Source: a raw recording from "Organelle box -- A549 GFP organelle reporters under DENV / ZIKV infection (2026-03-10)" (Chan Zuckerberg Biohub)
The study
Live human lung adenocarcinoma cells (A549), each well carrying one GFP-tagged organelle marker, were imaged in 3D every 6 h on a spinning-disk confocal, in two uninfected wells, one Dengue-virus well and one Zika-virus well per marker. The collection lets each marker and the cells' label-free appearance be compared with and without virus.

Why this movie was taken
It is one uninfected control field (well A4) of many for SLC3A2, a plasma membrane marker; no virus was added. Left: SLC3A2-GFP in grey, a maximum projection that may not span the whole cell depth, shown at gamma 0.7, so the brightest parts can saturate. Right: label-free phase of the same field, one plane, reconstructed from brightfield. There are only 4 frames, at 0, 6, 12 and 18 h after the first frame; cells can move, divide or detach unseen between them. Scale 0.353 µm per pixel, each panel about 210 µm wide. Contrast is fixed across the marker's movies; bleaching, drift and focus are not corrected. The field was not chosen for any event and may be uneventful.

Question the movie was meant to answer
Without virus, how do the SLC3A2-GFP signal and the cells' shape, number and arrangement compare across the four time points, as a baseline for the infected wells?

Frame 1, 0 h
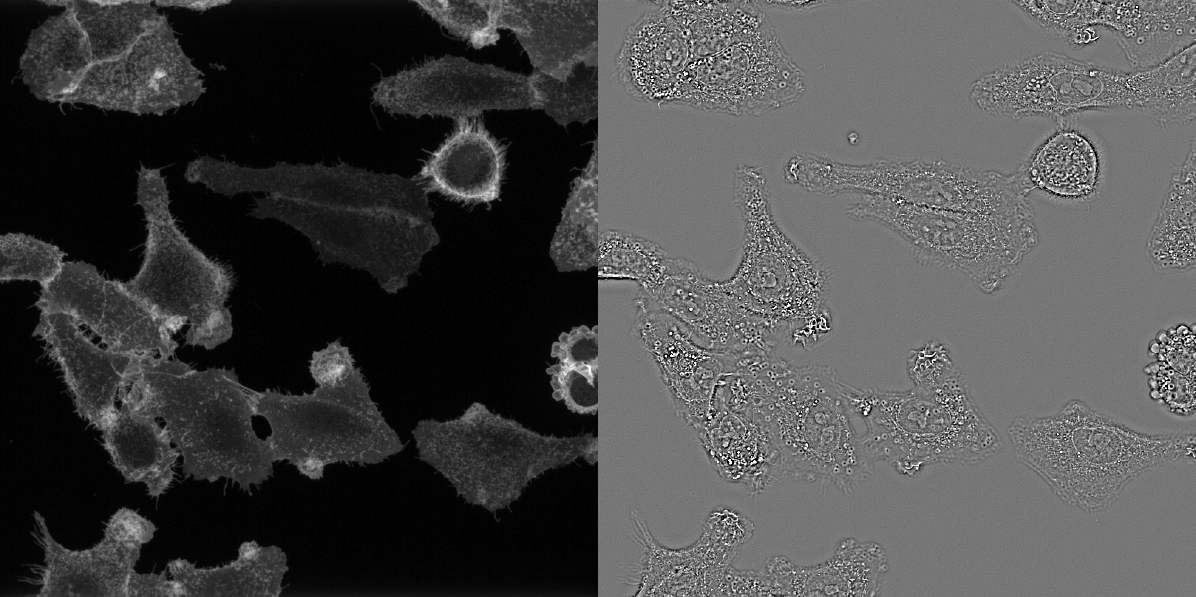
These are A549 cells, an epithelial lung adenocarcinoma line, sitting subconfluent in small islands with open substrate to spread and divide into. SLC3A2 (CD98hc) is a single-pass glycoprotein known from other work to escort amino acid exchangers such as LAT1 and xCT to the plasma membrane and to bind β1 integrins, linking nutrient uptake with adhesion. Its GFP tag therefore outlines the cell surface, and this virus-free well sets the baseline for how that surface, and cell shape and number, behave over 18 h.

The population now looks adherent and active. SLC3A2 coats whole cells and is brightest where membrane is folded, stacked or seen edge-on: neighbour contacts, fringing filopodia, short surface projections that are probably microvilli, and ruffled lobes at cell margins. Neighbours in the large island stay joined by fine membrane bridges across small gaps. Two adjoining cells are much dimmer, probably expressing less tagged protein, so brightness varies even without infection.

One cell has rounded up with a bright rim and radiating fibres, and phase shows no clear nucleus, which suggests mitosis. At the field edge, two blebbing, rounded compartments share a bright boundary; they may be daughters in late cytokinesis, though a dying cell cannot be excluded.

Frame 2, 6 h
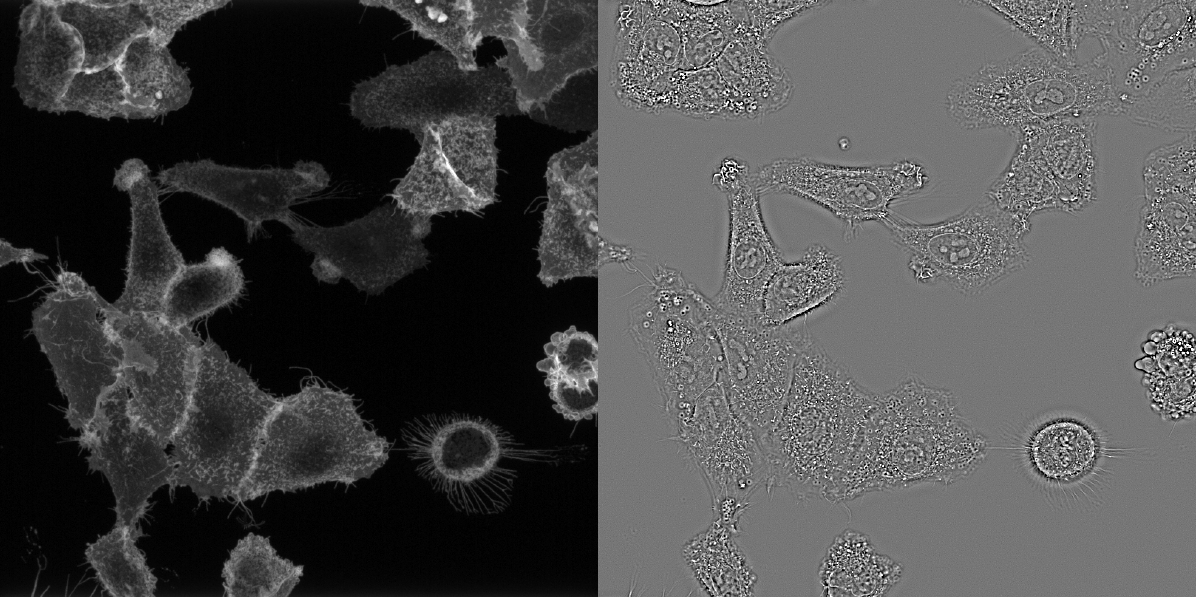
The uninfected cells keep cycling and rearranging, with probably more than one division completed in this interval. The cell rounded at 0 h has been replaced by two flattened cells that share a bright SLC3A2 seam, each with a nucleus in phase, so it very probably divided and respread within 6 h. At the top of the large island, one cell with one nucleus has become a narrow cell and a compact oval one, each nucleated and joined by a seam. This is very probably a second division, with rounding and splitting both unseen. A new seam in the upper-left cluster may mark a third.

Where a lone spread cell sat beside the island, a round cell is now ringed by long, straight fibres. Phase shows no nuclear outline but a central bar that looks like a metaphase plate, so it is probably the same cell in mitosis. In other epithelial cells such retraction fibres keep a memory of the footprint and guide respreading (PMC7614879).

Within the island, cells have closed gaps and SLC3A2 marks nearly continuous contacts. The two dim cells have pulled apart to a narrow link, their nuclei going from about 17 to 38 µm apart, and stay dim, consistent with stable low expression.

The blebbing pair at the edge is unresolved. Cytokinesis usually finishes well within 6 h, so a dying cell or failed division now seems likelier than normal late cytokinesis.

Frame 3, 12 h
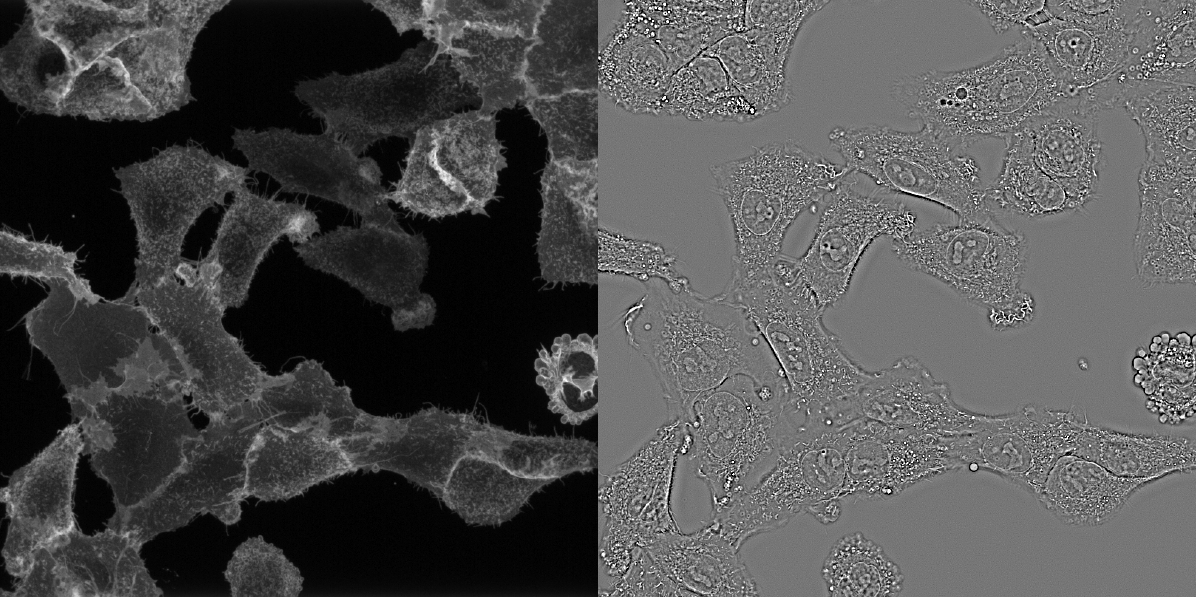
The uninfected population spreads and joins up most in this interval: SLC3A2-positive cells go from about 42% to 57% of the field, while signal per covered area barely changes, so there is more cell surface rather than brighter cells. The cell rounded at 6 h is gone, and three flat, nucleated cells lie around its place, two sharing a bright SLC3A2 seam. Two of the three are very probably its daughters, though which two is unclear. Together they form a chain continuous with the large island. Island end and chain now hold six nucleated cells where three stood at 6 h, so one division is not enough; a further unseen division or entry across the field edge must add to it. No cell is plainly in mitosis.

The narrow and oval pair above the island have spread and separated, each with its own nucleus.

On the island's left side, two cells have become smoother, the outer one most, probably by spreading thin. Ragged, uniformly brighter SLC3A2 patches lie between them, most simply overlapping lamellae whose membranes add their signal. Small gaps bridged by fine fibres show that contacts are still being remodelled.

The two dim cells remain dim and have only partly rejoined: a thin sheet links them at one end, but a gap persists and their nuclei are still about 34 µm apart.

The blebbing pair keeps its size, about 32 µm, and its bright surface. Persistence alone does not separate slow death from a failed division.

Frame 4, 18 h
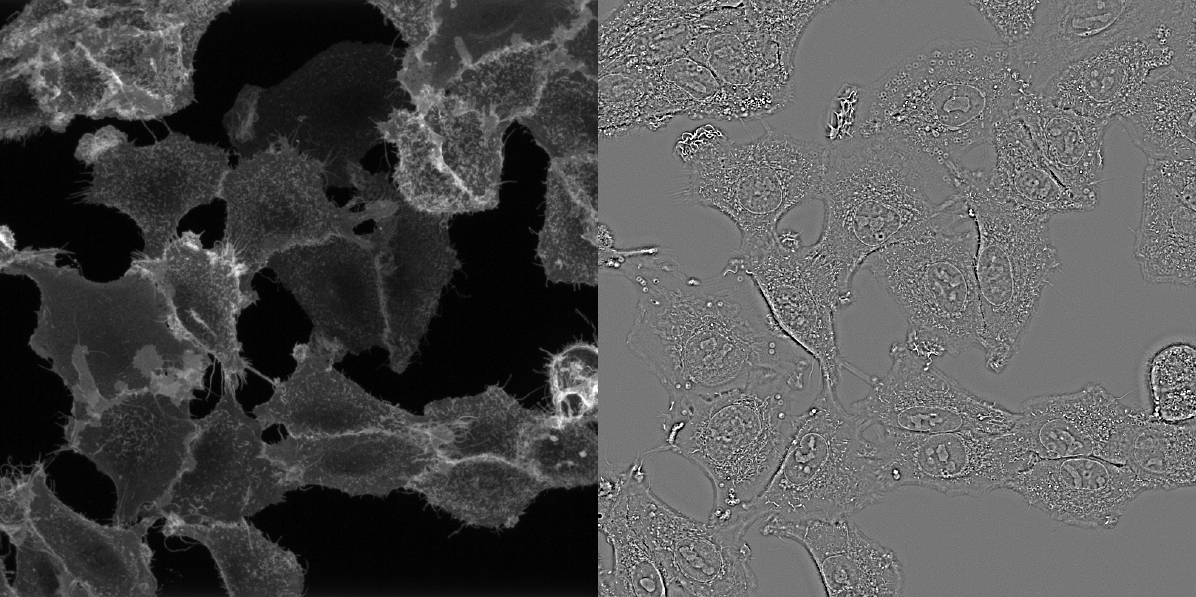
The uninfected cells spend this interval mostly spreading and rearranging, with no clear new division: the six nucleated cells of the chain are still six, while SLC3A2-positive cells cover about 65% of the field, up from 57%. The upper cell that carried a bright ruffled lobe at 12 h, one of the probable daughters from the island's top, has apparently moved toward that side, broadened and joined the dimmer cells. Two of these, probably the original pair, now lie side by side along an SLC3A2 seam with nuclei about 19 µm apart, so their separation was not lasting and low expression persists while contacts change. Above them, a cell that was already faint has spread broadly with a ruffled edge and fallen to about 60% of its 12 h brightness, most simply because its surface is stretched thin and smooth.

Lower in the island, neighbours have partly pulled apart. The central cell has shortened, leaving gaps crossed by fine fibres and one straight tether, probably membrane retained at adhesion points as the cell contracted. The broad left cell remains smooth, whereas the cell below now shows many short ridges, suggesting that surface projections are remodelled over hours. Their overlapping lamellae have changed shape but persist.

At the field edge, the blebbing body's place is taken by a smoother rounded cell with fibres, touching the chain. If it is the same cell, recovery argues against death; a newly arrived cell, perhaps in mitosis, is also possible.

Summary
SLC3A2-GFP coats the surface of these A549 cells. From other work, SLC3A2 links amino acid transport with integrin adhesion (PMC10562705). It looks brightest at contacts, ruffles, fringing protrusions and rounded edges, where folded, stacked or edge-on membrane probably adds signal.

At 0 h the cells form subconfluent islands, and one has rounded, probably in mitosis. By 6 h two flat cells sharing a seam occupy its place, and a cell at the island's top has become two nucleated cells, very probably a second division. A lone cell has apparently rounded, with retraction fibres and a plate-like bar suggesting metaphase. By 12 h it is gone and flat cells in its place join a chain extending from the island, so a third division is very likely. All fell between frames.

From 12 to 18 h cells mostly spread and rearrange: some contacts pull apart into fibre-crossed gaps while others form or persist. Two dim cells separate by 6 h, are partly linked at 12 h and lie side by side again at 18 h, dim throughout. A blebbing body lasts from 0 to 12 h; a smoother rounded cell, of uncertain identity, occupies its place at 18 h.

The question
The movie answers this partly. SLC3A2-GFP stays mainly at the surface in all four frames, with large differences between cells. Signal per covered area is nearly steady, about 12% higher at 18 h than at 0 h, with no net loss from bleaching evident; the dim pair stays at about half its neighbours' level. The main trend is growth in cell cover, from about 40 to 42, 57 and 65% of the field. Three other uninfected fields, from both control wells, also gain cover (from 44–54% to 61–79%) with signal per area up 2–16%. Shape varies widely: cells elongate, round, respread and flatten. Cell number probably rises through at least three inferred divisions (two from 0 to 6 h, one from 6 to 12 h); further nuclei in the chain at 12 h need another division or entry from the field edge. Islands become more connected, clearest from 6 to 12 h, while gaps persist at 18 h. Rounding, blebbing, dim expression and contact loss therefore occur without added virus and are not, alone, evidence of infection. One field cannot give their normal frequency.

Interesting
1. The first probable daughters stay paired from 6 to 18 h, with a seam brighter than most contacts in the field, whereas the pair from the island's top share a seam at 6 h and have separated by 12 h. Sister adhesion may hold the first pair while overlapping membrane brightens the seam. Pairing is fairly certain, its cause is not. Tracking every 10 minutes with a lipid membrane dye and E-cadherin staining would separate SLC3A2 enrichment from extra membrane.

2. The left island cells look smoother at 12 h, and the lower one carries short ridges at 18 h. Microvilli or folds may store membrane that spreading uses and retraction restores; spreading epithelial cells are known to draw on such reservoirs (PMC3728925). The texture change is clear, the mechanism a guess; a neighbour stays textured at 12 h, so focus is unlikely to be the whole cause. Live F-actin and 3D height imaging during controlled spreading would test it.

3. Compact, folded, often bright lobes appear at cell ends in every frame. They could be collapsing ruffles, macropinocytic sites or retracting tails; I am unsure which. Minute-scale imaging with fluorescent dextran, with and without EIPA (a macropinocytosis inhibitor), would show whether they take up fluid and whether they lead or trail movement.

